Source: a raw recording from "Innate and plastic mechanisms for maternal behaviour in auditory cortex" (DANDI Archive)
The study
The authors image calcium in excitatory or inhibitory neurons of the auditory cortex of female mice while playing tones, pup distress calls and calls morphed to be faster or slower. They ask how much of the cortex's sensitivity to pup calls is innate and how experience with pups and oxytocin shape it.

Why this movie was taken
It is one of many recordings, made at baseline and at stages of co-housing with a mother and litter. This C57BL/6 virgin female was tested for retrieval every 12 hours and had just begun to retrieve pups. Two-photon imaging in vivo of a calcium indicator (type not recorded) in excitatory neurons; a cell brightens as calcium rises with firing. The session name lists calls j1a and j3a (non-prototypical) and j8a (prototypical, with the most common interval between syllables); sound times are not stored. One grey panel, 232 frames about 0.26 s apart, 59.14 s, cut from raw frames 62-295 of 1220. A 3-frame (0.8 s) running mean and slight smoothing blur brief events; contrast is fixed. Motion and bleaching are not corrected. Scale not recorded; the picture may be rotated or mirrored.

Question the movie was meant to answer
Which excitatory neurons, if any, change their calcium signal while prototypical and non-prototypical calls are played, and when?

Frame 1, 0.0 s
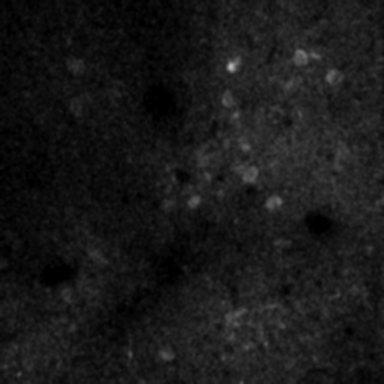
Excitatory neurons of the auditory cortex receive sound-driven input from the thalamus and from one another. When they spike, voltage-gated calcium channels open and calcium binds the indicator, so a cell brightens within a fraction of a second and fades over roughly a second as calcium is pumped out and unbinds. In other work, local inhibition keeps this firing sparse, and experience with pups, aided by oxytocin, reshapes which calls drive it. Here the experiment probes whether a virgin female who has just begun retrieving has neurons that respond to calls with prototypical timing, to altered timing, or to both.

The network looks largely quiet at this moment. A dozen or so somata stand out faintly, several as rings because the indicator probably stays out of the nucleus, while the haze between them comes from neuropil, the mesh of dendrites and axons. Blood vessels, which contain no indicator, probably make the large dark gaps and shade tissue beneath them. One small, compact cell is much brighter than its neighbours; it could be firing, or it could simply hold more indicator or have high resting calcium. A single frame cannot separate these, so it serves as the baseline for later changes.

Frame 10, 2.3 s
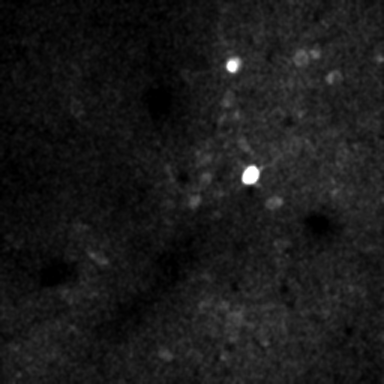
One excitatory neuron, a faint ring at the start, has fired strongly, probably in a burst of spikes. By 0.5 s calcium has lit its cytoplasm around a darker nucleus, and by 0.8 s the whole soma exceeds the display range, so its true peak and any early decline are hidden. Its dendrites brighten too, probably because spikes travel back into them and open calcium channels there. They fade by about 2 s while the soma stays bright, as expected if thin processes, with more membrane per volume, clear calcium faster.

The small compact cell brightens separately between 1.5 and 2.0 s, so it is probably a live, firing neuron and not just one rich in indicator. Most neighbours barely change, which argues against tissue movement and fits sparse firing. The two cells' onsets differ by over a second; without sound times, either could be call-driven or spontaneous.

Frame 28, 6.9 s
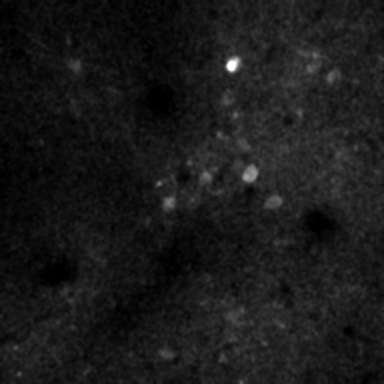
The excitatory neuron that fired strongly is now clearing its calcium. Its soma leaves saturation by 4.6 s, then fades more slowly, and at 6.9 s is still well above its starting level. My opening estimate of a one-second fade was too short here: a heavy calcium load, slow indicator unbinding or further spikes probably prolong the tail. The compact cell keeps a saturated core throughout, so its lit area shrinking after about 4.6 s suggests only a partial decline, from continued firing or high resting fluorescence.

A soma left of the recovering neuron probably fires: its signal more than doubles between 3.9 and 4.6 s, rises a little further by 6.1 s, when bright spots and thin processes light beside it, and then begins a slow fade. A point-like structure above the recovering neuron brightens slightly earlier, from 3.8 s, and stays raised to about 6 s; it is probably a dendrite or axon of a cell outside the plane. The sharp rise and slow decline suit calcium entry, and the tissue hardly moves sideways, but a small shift in depth could still account for faint somata that come and go. No broad network response to a call is evident.

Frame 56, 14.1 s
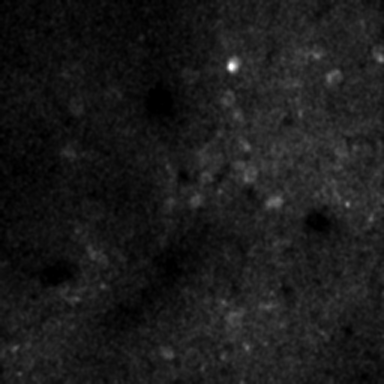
The excitatory neuron that fired strongly has almost finished clearing its calcium. Its soma dims steadily and by 14.1 s is again a faint ring around a dark nucleus, close to its opening look. Its neighbour just below and to the right holds nearly steady, so extrusion and indicator unbinding, rather than focal drift, probably explain most of this roughly ten-second tail. No renewed burst is visible.

The compact cell does not simply decline. Its signal falls until about 9.2 s, rises modestly to a second peak near 10.2 s, falls again, and is climbing once more from 13.8 s, so it probably keeps firing. The point-like structure above the recovering neuron, weakly active around 4 to 6 s, flashes much more strongly between 9.0 and 9.7 s, alongside the compact cell's first rise, and is nearly gone by 12.8 s. Fine processes nearby light at 10.5 s; these are probably dendrites or axons of cells whose bodies lie outside the plane. By 14.1 s a soma at the right edge has brightened as the compact cell turns up again, perhaps newly firing, though drift could have exposed it. Two small coincidences are not enough to show a shared, call-locked response.

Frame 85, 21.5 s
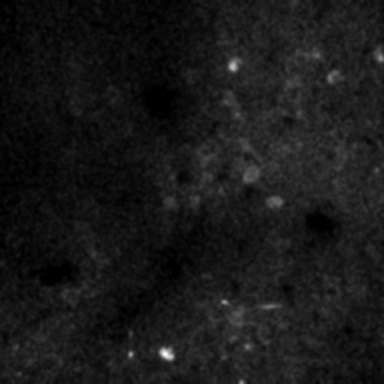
A second excitatory neuron, low in the field, fires strongly between 18.9 and 20.2 s. Its soma goes from barely visible to beyond the display range, and by 21.5 s it is dimming as calcium is cleared. A curved process beside it lights at 20.2 s and has largely faded by 21.5 s, probably a dendrite invaded by spikes.

Two point-like structures and a short process to its upper right brighten together by 15.1 s, fade by 17.9 s and brighten again from 19.2 to 20.0 s. They probably belong to one neuron whose body lies out of plane, or share input. The low soma stays dim at 15 s, so it is unlikely to be their source. The compact cell completes its rise at about 15.1 s, together with this group, but only fades through the group's second event.

The right-edge soma flashes at about 19.5 and 21.0 s, and the point above the first neuron brightens weakly near 19.2 s. The tissue slips sideways by less than a tenth of a soma's width around 18.4 s and returns by 19.5 s, so the cluster near 20 s follows a small movement, and arousal could contribute as well as a call. Most somata join neither event.

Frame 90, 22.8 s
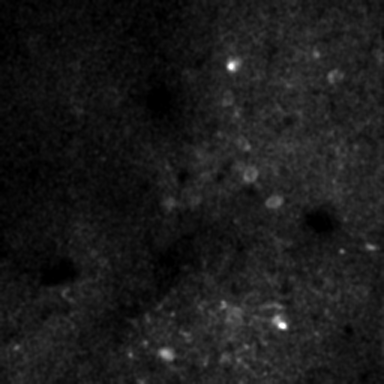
A third compact structure low in the field, to the right of the neuron that fired around 20 s, probably fires now. It is barely visible at 22.3 s and passes the display range by 22.8 s, the rapid rise expected when spikes open calcium channels. It is small and uneven, so it could be a soma cut at its edge or a thick dendrite. The compact cell brightens again over the same half second, and two processes near the right edge light together. A shared input, perhaps a call, could cause this coincidence.

The focal plane also seems to shift, though: steady somata change outline and fine structures emerge across the lower field, so some of this brightening may be exposure. The brighter of the two right-edge processes also appeared for a moment near 18.2 s, while the tissue was displaced, which makes exposure more likely for it than for the third structure. The right-edge soma dims smoothly from its 21.0 s flash to near its starting level by 22.8 s, about as fast as the small low neurites, so brief firing there remains plausible. The neuron that fired around 20 s keeps clearing calcium.

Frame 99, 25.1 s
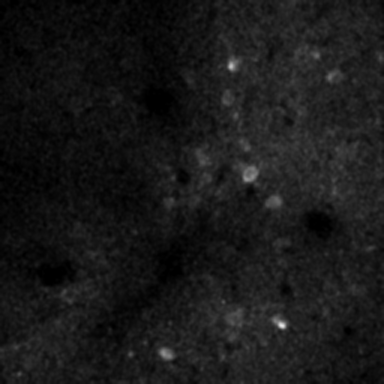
The excitatory neuron that fired strongly at the start probably fires again, this time weakly. Its ring of cytoplasm brightens from about 23.8 s, climbs in steps, and is still rising at 25.1 s around a darker nucleus, as a few successive spikes might produce; it stays well below its first flash. Its lower-right neighbour does not brighten, which favours calcium over a general focus change, though that neighbour's altered outline means drift cannot be excluded. A soma to its left brightens slightly earlier, nearly doubling between 23.0 and 23.8 s, and then partly fades.

The near-coincident activity around 22.8 s mostly subsides. The compact cell dims, while the two right-edge processes and the fine structures low in the field are largely gone by 24.1 s. Rapid clearance from thin neurites could contribute, but a small dark gap emerges nearby at the same time, so part of this loss is probably a focal shift. The third compact structure falls by more than half its rise to 24.3 s, then brightens a little again through 25.1 s as the first neuron climbs. It was therefore not merely exposed for a moment; it may have fired again, and the two could share input.

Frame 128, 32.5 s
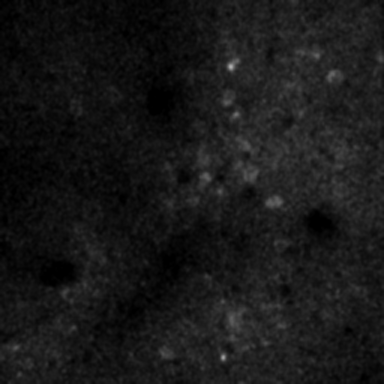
Most of the earlier activity winds down, then a small new set of cells and processes becomes active around 30 s. The first strongly firing neuron reaches the top of its weak event at about 25.6 s and loses roughly three quarters of it within a second and a half, with a faint tail beyond, while its lower-right neighbour holds steady. This peak and clearance support a small calcium load from few spikes. The third compact structure loses most of its signal by 26.4 s, quicker than the first neuron's large somatic tail, so a thick dendrite now seems likelier than a soma, though drift may contribute.

Between 29.4 and 30.2 s, a soma left of that neuron more than doubles its signal, probably from a short burst, then mostly fades by 32.5 s. Low in the field, two points and a short process light together at 30.0 s, apparently the same group seen at 15.4 and 20.2 s. The neuron that fired around 20 s stays dim, again arguing against it as their source. Their recurrence fits one out-of-plane neuron or shared input.

The compact cell climbs from 30.0 to 30.7 s and the right-edge cell flashes at about 30.5 s. These rises fall within about a second while the tissue stays still sideways, so movement explains them less readily than at 22.8 s. A call could drive this loose cluster, but most somata do not join it. By 32.5 s a separate low point is starting to brighten.

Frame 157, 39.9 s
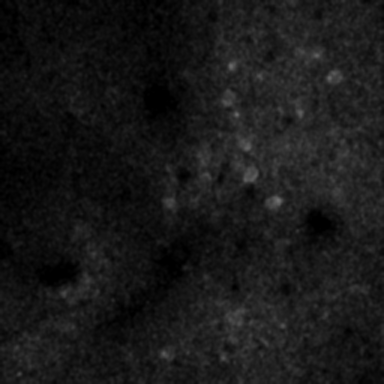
The excitatory neuron that fired strongly at the start fires a third time, between 33.8 and 34.6 s. Calcium fills its soma quickly while its lower-right neighbour holds steady, so this is firing and not a focus change. The event looks larger than the one near 25 s but stays below the saturating first flash. About two thirds of the signal is gone within two seconds, and a faint tail remains at 39.9 s. Even compared from the same brightness downward, this clearance is faster than after the first flash, which fits a smaller calcium load or fewer trailing spikes.

Other cells follow different timing. A low point distinct from the recurring group peaks at 33.0 to 33.3 s and fades by 36.4 s; the group itself rises only weakly, near 33.6 s. The soma farther left of the first neuron, which also lit around 4.6 s, brightens between 36.4 and 37.6 s, with thin processes lit beside it at 37.6 s, then dims by 39.9 s. Soma and processes lighting together suggest a few spikes rather than exposure. The compact cell rises slightly around 36.4 s.

The first neuron's repeated events could follow calls, but their spacing is uneven and few cells join, so spontaneous firing remains possible.

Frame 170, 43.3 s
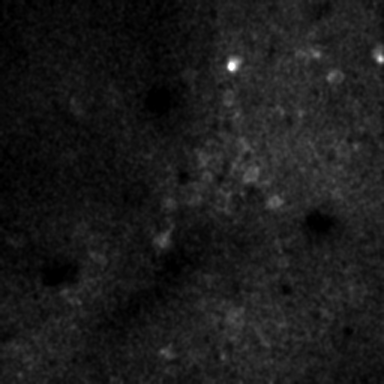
After about two quiet seconds, at least two separated neurons fire almost together. The compact cell, dim through 42.2 s, begins to brighten by 42.8 s and passes the display range by 43.3 s, as expected when a burst of spikes opens calcium channels. A cell at the right edge brightens over the same half second. Nearby ring-shaped somata stay steady or dim slightly, so focus alone is unlikely to explain these rises. The first strongly firing neuron shows no new flash.

A third cell, beside the dark vessel shadow left of centre, appears faintly at 42.8 s and is clearer by 43.3 s, with a short process that is probably a dendrite. It may be firing weakly, but a small dark gap emerges low in the field at the same time, so focal drift could be exposing it.

The compact cell and this same right-edge cell also rose within about a second of each other near 14 and 30.5 s, which makes shared input worth considering. The tissue slips slightly sideways from 41.2 to 42.2 s, just before the two cells rise. A call could drive both, but so could arousal as the mouse moves.

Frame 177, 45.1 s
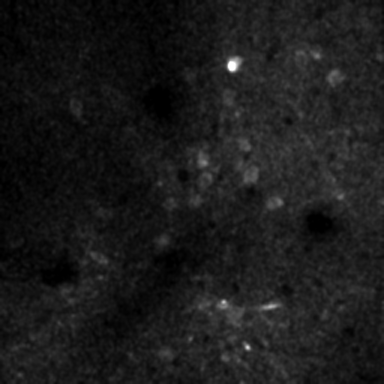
A recurring group low in the field becomes active again: two points and a short process rise together from about 44.5 s and are bright by 45.1 s. The compact cell stays saturated and brightens a little further at the same moment. The neurites are apparently the same structures as at 15.4, 20.2 and 30.0 s, so a single out-of-plane neuron's dendrites or shared input remains likely. The gaps between these events are roughly 5, 10 and 15 s, but a weak joint rise near 33.6 s breaks that series, so the timing gives no good evidence of a regularly repeated sound.

A soma left of the first strongly firing neuron, the one that brightened near 23.6 s, brightens again between 43.8 and 44.5 s, with the ring below it becoming clearer, so this mixes possible weak firing with a focal shift. The right-edge cell falls from its 43.3 s peak to near its starting level by 44.5 s, and the cell beside the vessel shadow loses its process and dims. The right-edge cell's fade is no faster than those after its earlier flashes, and the tissue is steady sideways meanwhile, so brief firing remains plausible; a shift in depth could still explain the joint loss.

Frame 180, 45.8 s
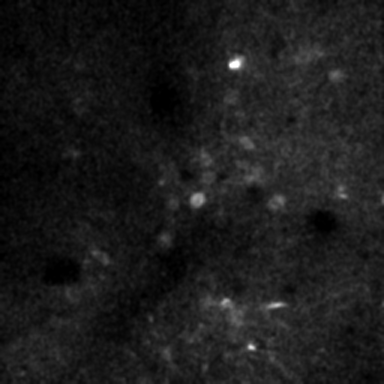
A soma in the central cluster, below and left of the first strongly firing neuron, probably starts to fire. It is barely visible at 45.1 s, brightens by 45.3 s and continues to 45.8 s, when it is a filled disc with a slightly darker centre, consistent with calcium rising in the cytoplasm around the nucleus. The tissue also moves: most cells and vessel shadows are displaced together by about a tenth of a soma's width, and the first neuron's ring breaks up while a soma toward the upper right dims and loses its outline. This joint loss of structure points to a depth shift, so part of the new soma's rise may be exposure. A tail lasting several seconds would favour firing.

The compact cell stays saturated and the recurring low group stays bright despite the movement, so their calcium probably remains raised. The right-edge cell that flashed at 43.3 s stays dark. Two other structures become clearer as the tissue shifts, one lower on that edge and an uneven one beside the right-hand vessel; they may be firing, but the timing makes exposure at least as likely.

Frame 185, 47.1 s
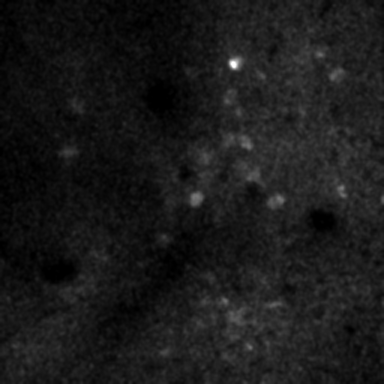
The recurring low group is now clearing its calcium: both points and the short process dim in step from 46.1 s and are only faint by 47.1 s. The nearby ring-shaped soma, lower right of the first strongly firing neuron, stays nearly steady, so extrusion and indicator unbinding probably explain most of this loss. Their shared decline, after a shared rise, again fits dendrites of one out-of-plane neuron, though common input remains possible.

The soma that lit in the central cluster dims by about 46.6 s but stays well above its 45.1 s level. That lingering signal favours a modest burst of spikes, although the tail is still too short to exclude exposure. The compact cell keeps a saturated core while its lit area shrinks, probably as its calcium begins to fall.

The soma toward the upper right regains its outline and others emerge at the far left and above the cluster, so the focal plane is probably still shifting. No new strong firing appears.

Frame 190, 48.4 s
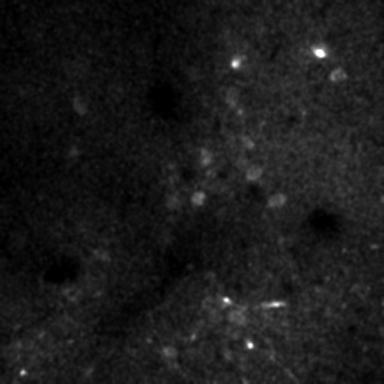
A previously dim compact structure toward the upper right, just above a ring-shaped soma, now fires strongly. Its calcium begins rising by 47.4 s, passes the display range by 47.6 to 47.9 s and stays high at 48.4 s, as a burst of spikes would produce. The ring beside it gains only a sharper outline, so a focus change alone is an unlikely cause. It could be a small soma cut at its edge or a thick dendrite. The compact cell keeps dimming meanwhile, so the two do not share this event.

The recurring low group brightens together again from about 47.6 s, only a second after fading, and a point near the lower left joins at 48.1 s. Renewed firing is likely, but fine processes emerge nearby, the first strongly firing neuron's ring re-forms and a structure toward the right fades. The tissue has also moved sideways by about a fifth of a soma's width, the largest displacement so far, so the plane is still moving. Drift may therefore have contributed more to the group's earlier dimming than I allowed.

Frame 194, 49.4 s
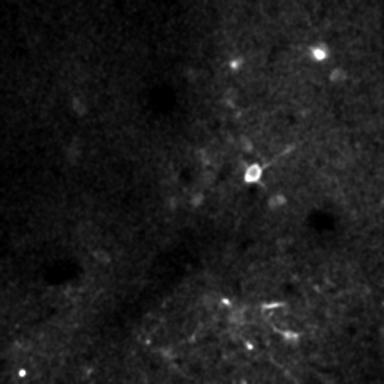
The excitatory neuron that fired strongly at the start bursts again, its fourth and strongest event since that first flash. Its ring begins to brighten at 48.9 s and parts of the cytoplasm pass the display range by 49.4 s, while the nucleus stays darker. Thin processes at its upper right and lower right light with the soma, probably dendrites invaded by spikes. Its lower-right neighbour holds steady, so calcium entry explains this better than focus.

Low in the field, an uneven structure and a curved process emerge from 48.6 s, reaching toward the recurring group's short process. They could belong to one neuron, but other fine processes appear and central somata fade, so drift probably reveals some of them.

The upper-right structure stays saturated and its lit area grows, suggesting continued firing, and the lower-left point remains bright. With the compact cell still dimming, activity is clustered but staggered: a call could contribute, but no single shared onset is evident.

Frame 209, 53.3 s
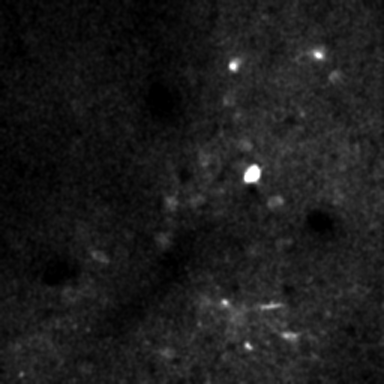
The excitatory neuron that fired strongly at the start continues a large burst, comparable to its first flash. Calcium signal fills the whole soma beyond the display range by 50.2 s and keeps most of it there through 53.3 s, hiding the peak. The saturated area shrinks until about 51.7 s, then grows again by 52.7 s, so the cell probably adds further spikes. Its dendrites are lit at 50.2 s, fade by 50.7 s and are almost gone by 52.0 s while the soma stays bright. This repeats the opening pattern and supports quicker clearance from thin processes, although the later somatic spikes also help keep the soma bright.

The upper-right structure dims gradually and the lower-left point fades over about three seconds, as expected for calcium clearance. The compact cell rebrightens from about 52.0 s, probably with new spikes, at about the time the first neuron's signal grows again. The recurring low group stays raised and dims only slightly.

Faint somata emerge left of centre by 53.3 s while one at the far left fades, so focal drift probably continues. Two cells rising together near 52 s could share input, but there is still no clear shared response to a call across the field.

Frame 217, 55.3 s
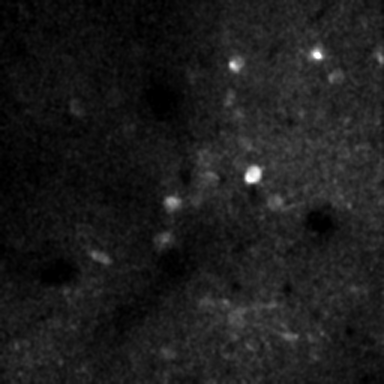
A soma at the left of the central cluster now fires, probably with a short burst of spikes. It appears to be the same soma that lit around 4.6 and 37.5 s, and this is its largest event. It brightens between 53.3 and 54.0 s, with short processes at its upper right and lower right that are probably dendrites, then stays raised to 55.3 s as the processes fade. The soma just to its right does not rise with it, which favours calcium entry over exposure.

The recurring low group dims in step from 53.5 s and is faint by 55.0 s, again fitting one neuron's dendrites or shared input. The first strongly firing neuron has begun leaving saturation and shows internal texture at 55.3 s, almost six seconds after it saturated; after its opening flash it had cleared the display limit within four. A larger load or continued spiking probably explains the difference.

Around 55.0 s the right-edge cell, a far-left soma, the cell beside the vessel shadow and the elongated body beside the left vessel shadow become brighter, and the compact cell broadens and starts to rise again. Several cells may share a drive here, but so many faint outlines changing together also suggest that the plane has shifted again. This is not clear evidence of a shared response to a call.

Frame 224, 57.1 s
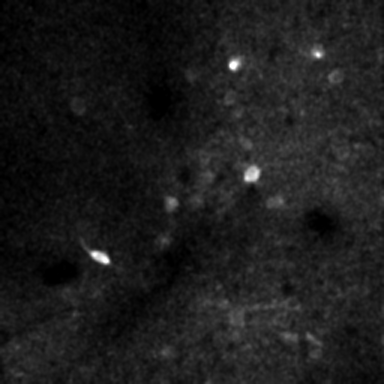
An elongated neuron beside the left vessel shadow now fires strongly, probably in a burst. Its body, steady and moderately bright through 55.8 s, brightens abruptly by 56.3 s, passes the display range soon after and stays there at 57.1 s. A thin process at its upper left lights with it and a fainter one at the opposite end follows, probably dendrites invaded by spikes. By 57.1 s their outer parts are fading while the soma stays bright, again fitting quicker clearance from thin processes.

The compact cell also fires just before it: an unsaturated, broken disc at 55.3 s, it fills to a saturated core by 56.1 s and is only beginning to dim at 57.1 s. The cell beside the central vessel shadow and the right-edge cell reach brief peaks near 55.7 s and then fade.

The focal plane shifts around 56.3 s: a central soma changes from a cap to a ring, and the right-edge cell is gone by 57.1 s. The elongated body kept its shape and position as it brightened, however, so calcium entry is likelier than exposure. The first strongly firing neuron and upper-right structure keep dimming, as does the soma that fired around 54 s, though drift may contribute there. The elongated and compact cells rise about half a second apart, so this could be shared input, call-driven or not, or chance.

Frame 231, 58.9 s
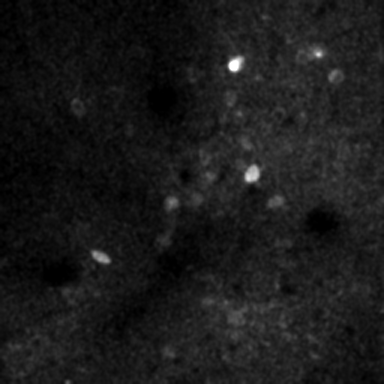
The elongated neuron beside the left vessel shadow is clearing its calcium soon after its burst. Its thin process fades through 57.9 s and is gone by 58.4 s, while the body leaves saturation within about a second and dims further by 58.9 s. The first strongly firing neuron needed more than six seconds to leave saturation, so this cell probably took on a smaller calcium load, though a depth shift could speed its apparent fade.

The compact cell fires again: its saturated core widens from about 58.4 to 58.9 s while the ring-shaped soma toward the upper right changes little, which favours calcium entry over focus. The first strongly firing neuron still holds more than a third of its signal over nine seconds after this burst began; after its opening flash it was nearly back to its starting level by then. Small upturns along the way suggest that spikes keep renewing its calcium, though drift may add to them. The upper-right structure keeps dimming.

The fine processes low in the field fade progressively to 58.4 s, as clearance would produce, but a small ring among them appears near 57.3 s and is lost by 58.4 s, so the plane is probably still moving. A few cells are firing at separate times; without sound times, none can be assigned to a call.

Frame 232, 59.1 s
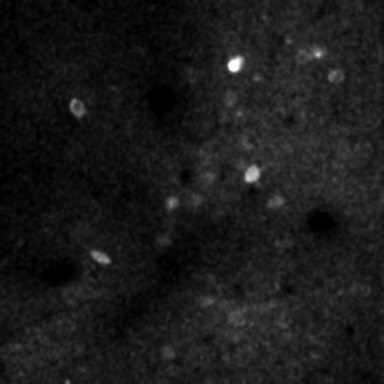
A far-left excitatory neuron probably begins to fire as the recording ends. Its soma, a faint ring at 58.9 s, reaches about two and a half times its former height above the background by 59.1 s around a still darker nucleus, as expected when spikes open calcium channels and the indicator reports calcium in the cytoplasm. A short stub at its lower end may be the base of a dendrite. This cell came and went with apparent focal shifts around 53 and 55 s, and a fine process in the central cluster fades now, so some movement continues. Its ring was already in view and keeps its shape and position, however, and the elongated neuron barely changes, so calcium entry is likelier than exposure.

The compact cell stays saturated and the first strongly firing neuron stays high. The new rise follows the compact cell's last brightening by about half a second, so a shared input is possible. The movie stops before the decay that would test whether this was firing.

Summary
Excitatory neurons of the auditory cortex fire when thalamic and local cortical input brings them to threshold. Calcium then enters through voltage-gated channels, the indicator brightens, and extrusion and unbinding dim it over seconds. Here visible firing is sparse and mostly staggered. One central neuron bursts at 0.5–0.8 s, probably fires again near 25 and 34 s, and bursts strongly at 49 s. In both large bursts its dendrites light with the soma but fade first, probably because thin processes clear calcium faster. The compact cell rises repeatedly, most clearly around 2, 10, 15, 23, 30, 43, 52, 56 and 58 s. A low neuron fires at 19–20 s, and a nearby group of neurites brightens together at 15, 20, 30, 45 and 48 s, and weakly at 34 s. A soma left of the central cluster fires around 4.6, 37 and 54 s. From 47 s an upper-right structure, an elongated neuron (56 s) and probably a far-left neuron (59 s) join. The tissue slips briefly at 18 and 42 s and stays displaced from 45 s, which makes weaker later events uncertain.

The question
The movie answers partly which neurons change and when, but not at all whether calls cause it. The clearest changes are in the central neuron (ring at 0.0 s, saturated by 0.8 s; bursting again at 49.4 s), the low neuron (20.2 s), the compact cell (43.3 s), the upper-right structure (47.6–49.4 s) and the elongated neuron (56.3–57.1 s). Most visible somata change little. In other cortex imaged this way, most single spikes go undetected (PMC8060029), so a steady soma need not be silent. Small groups do rise within about a second of each other, near 15, 20, 23, 30, 43, 45 and 55 s. The cluster near 30 s comes while the tissue is steady; those near 20, 43 and 45 s come with or just after a slip. At most five of eighteen followed structures start within about half a second of each other, no more than expected from independent timing. Without sound times or call order, responses to prototypical and non-prototypical calls cannot be separated from spontaneous firing.

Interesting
First, two points and a short process low in the field rise and fade almost identically (correlation about 0.98), while the nearby soma follows its own course. They do the same in another recording of this field. They could be dendrites of one out-of-plane neuron or share input. Their co-activity is fairly certain, its source is not. Volumetric imaging or sparse labelling could trace them.

Second, the central neuron clears calcium at different rates. From the same brightness, it falls over the same range in about 2.3 s after the first flash and 1.5 s after the event at 34 s. About nine seconds after the onset of its 49 s burst it still holds over 40% of its signal, against under 10% after the first. Spike number or later spikes could explain this; the difference is fairly certain, the cause a guess. Simultaneous electrical recording would test it.

Third, detected onsets come more often after 47 s, about 1.4 per second against 0.9 before. This could reflect a change in arousal, a new call, chance, or different cells brought into view, since it follows the lasting displacement at 45 s. Confidence is low. Motion-corrected longer recordings, aligned to sound times, pupil size and locomotion, with silent trials, could decide.

